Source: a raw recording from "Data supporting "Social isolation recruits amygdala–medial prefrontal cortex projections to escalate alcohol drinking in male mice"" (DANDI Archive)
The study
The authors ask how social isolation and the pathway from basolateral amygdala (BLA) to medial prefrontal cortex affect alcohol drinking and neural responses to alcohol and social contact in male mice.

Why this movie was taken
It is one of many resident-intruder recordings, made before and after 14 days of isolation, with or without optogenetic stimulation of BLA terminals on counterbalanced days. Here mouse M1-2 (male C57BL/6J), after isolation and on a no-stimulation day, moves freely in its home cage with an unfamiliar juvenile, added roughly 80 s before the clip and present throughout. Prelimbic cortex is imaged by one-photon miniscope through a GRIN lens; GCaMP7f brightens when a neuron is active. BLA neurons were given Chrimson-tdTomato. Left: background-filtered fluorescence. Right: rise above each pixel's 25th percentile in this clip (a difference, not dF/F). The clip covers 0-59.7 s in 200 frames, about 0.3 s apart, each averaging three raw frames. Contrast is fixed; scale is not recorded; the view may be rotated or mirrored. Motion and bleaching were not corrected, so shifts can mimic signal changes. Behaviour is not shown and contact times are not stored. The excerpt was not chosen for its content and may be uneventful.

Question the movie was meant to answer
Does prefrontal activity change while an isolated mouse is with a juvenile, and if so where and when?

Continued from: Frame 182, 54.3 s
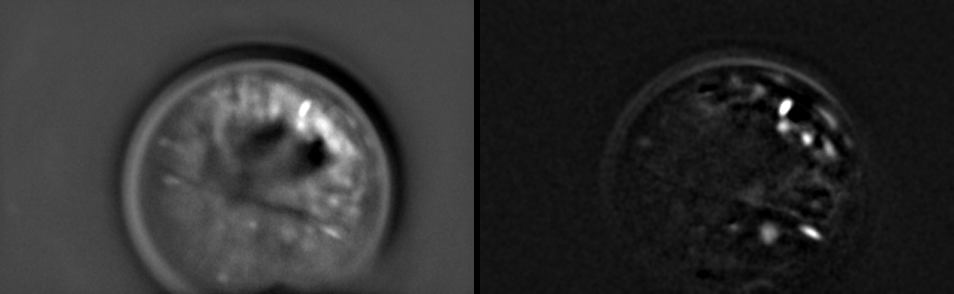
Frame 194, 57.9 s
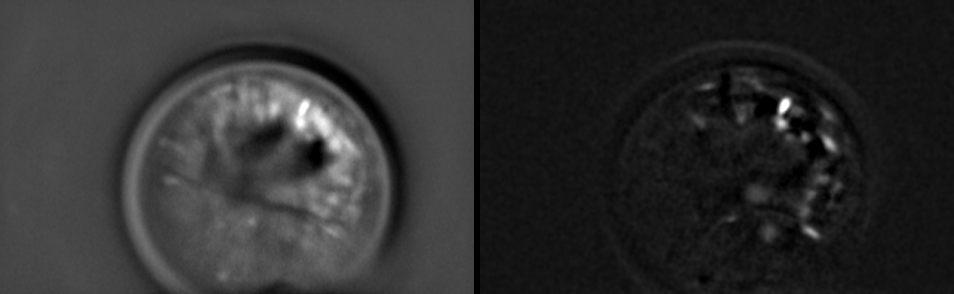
Activity in the prelimbic chain narrows as several co-active neurons drop out at different rates. The leading neuron is nearly level from about 55.8 to 57.9 s, where calcium clearance alone should have cut its signal noticeably, so spiking probably continues; its soft neighbour also holds. The nearer of the two cells further along fades steadily, including from 56.1 to 57.3 s when the rim is nearly still, while the outer one's signal varies with tissue position and cannot be timed. Any input they shared thus did not keep them matched.

On the other side of the leader, an elongated cell emerges by 54.9 s, peaks near 55.5 s and then declines. It is the cell that was active between about 19 and 34 s, now firing again: it is absent at 54.3 s but clear at 56.1 s with the rim similarly placed, so a brief spike burst is likely. A second spot beyond it is less secure.

Across the vessel, the intense edge cell peaks near 54.6 s and then dims along with the soft source, as expected when firing tapers and calcium is cleared. The soft source nearer the chain is faint at 57.3 s and clearer at 57.9 s, perhaps firing again, though the tissue shifts then. The juvenile's role remains unknown.

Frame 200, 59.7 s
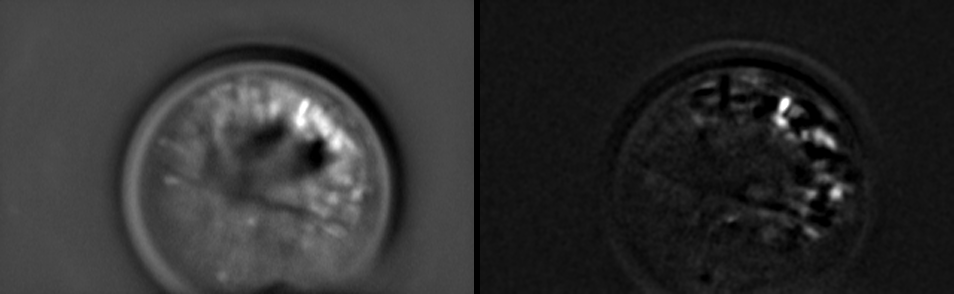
The prelimbic chain ends the clip with a few cells still firing, one of them a cell from the opening seconds. The leading neuron barely changes through 59.7 s, so spiking probably continues to resupply its calcium, and its soft neighbour strengthens again by 58.8 s and holds. Further along the chain, near the lens edge, a faint spot is clearer by 58.5 s, when the rim is near its usual position, and becomes compact and bright by 59.1 s. It lies where one of the bright pair stood at 0 s, at a site that also rose near 12 and 38.4 s, so it is probably the same neuron firing again. Its partner stays low, so the two remain separately driven.

The tissue shift from 58.8 s makes the outer cell's added lobe, the dark pockets and the vessel line doubtful. Both soft sources are still present at 58.5 s, supporting real activity, but fade afterward, perhaps partly through displacement.

Across this minute, small groups turned over with partly separate timing and no clear field-wide rise, and many sites fired more than once. Without contact times, this turnover cannot be distinguished from ongoing activity unrelated to the juvenile.

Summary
Prelimbic neurons integrate long-range input, including from the BLA, with local excitation and inhibition. When they spike, calcium enters and GCaMP7f brightens, then fades as firing slows and calcium is cleared. BLA axons were not stimulated here, so the movie samples the circuit's own activity.

Small groups of cells took turns, mostly along one lens edge. A pair already fading at 0 s gave way to a far-end cell from 6.0 s, then to a two-lobed group, a soft inward cell and an isolated cell across the vessel by 10.8 s. A mid-chain neuron dominated from 13.8 to 18.9 s. Onsets then moved along the chain to 23 s, while two sources in the quieter region rose together at 22.2 and again at 28.2 s. Two adjacent cells fired intensely from about 37 s and were fading by 40 s. Soft sources near the vessel peaked near 47–48 s, and another leading neuron rose from about 51 s and remained active at 59.7 s. About a dozen sites rose more than once; one cell of the opening pair rose again near 12, 38.4 and 58.5 s. Tissue shifts made some weaker changes doubtful.

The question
The movie answers this partly. Prelimbic activity does change while the juvenile is present, locally and mainly in the edge chain, with additional cells across the vessel. The clearest evidence is the two-lobed group rising at 8.4–10.2 s, the strong neuron at 13.8–18.9 s, the adjacent pair from 37 s and the leader from 51 s. These signals remain after tissue movement is taken into account. No clear field-wide rise occurs.

Whether the juvenile causes these changes is not answered. The clip has no pre-juvenile baseline or contact times, and one mouse in one condition cannot show an effect of isolation or BLA input. Another mouse of the study, recorded with a juvenile before isolation, also shows sparse turnover, so turnover itself is no sign of isolation. In other work with juveniles in the home cage, 152 of 663 prefrontal neurons were more active and 128 less active during social interaction, and cells were also active when the mouse was alone (PMC8118626).

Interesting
1. Most responses fade smoothly, commonly with half-times of about 2–7 s, and those in three other mice are similarly slow. Long brightness alone is therefore weak evidence of sustained firing. Two cells fade much less than this, at 15–18.9 s and after 55.8 s, and may truly keep firing; in rats, most medial prefrontal cells fire only transiently while information is held (PMC10728550). Confidence is moderate, since overlapping cells could prolong a signal. Source separation and simultaneous electrophysiology would test it.

2. Neighbours often follow separate courses, and onsets across the field are no more clustered than after random shifts of each cell in time. Yet two separated sources rise together twice, at 22.2 and 28.2 s, and the pair at 37 s starts nearly together. Selective inputs or small coupled ensembles could explain this. Confidence is moderate for separate timing but low for coupling, because the events are few and the pair could be one neuron. Longer recordings, two-photon imaging and targeted single-cell stimulation would help.

3. Responses cluster along one lens edge, perhaps marking a more active layer or subregion. Confidence is low: active cells fill a different part of the lens in the other mice, so lens placement, uneven expression, tilt or focus could do the same. Histology registered to the lens and imaging at several focal depths would distinguish these.

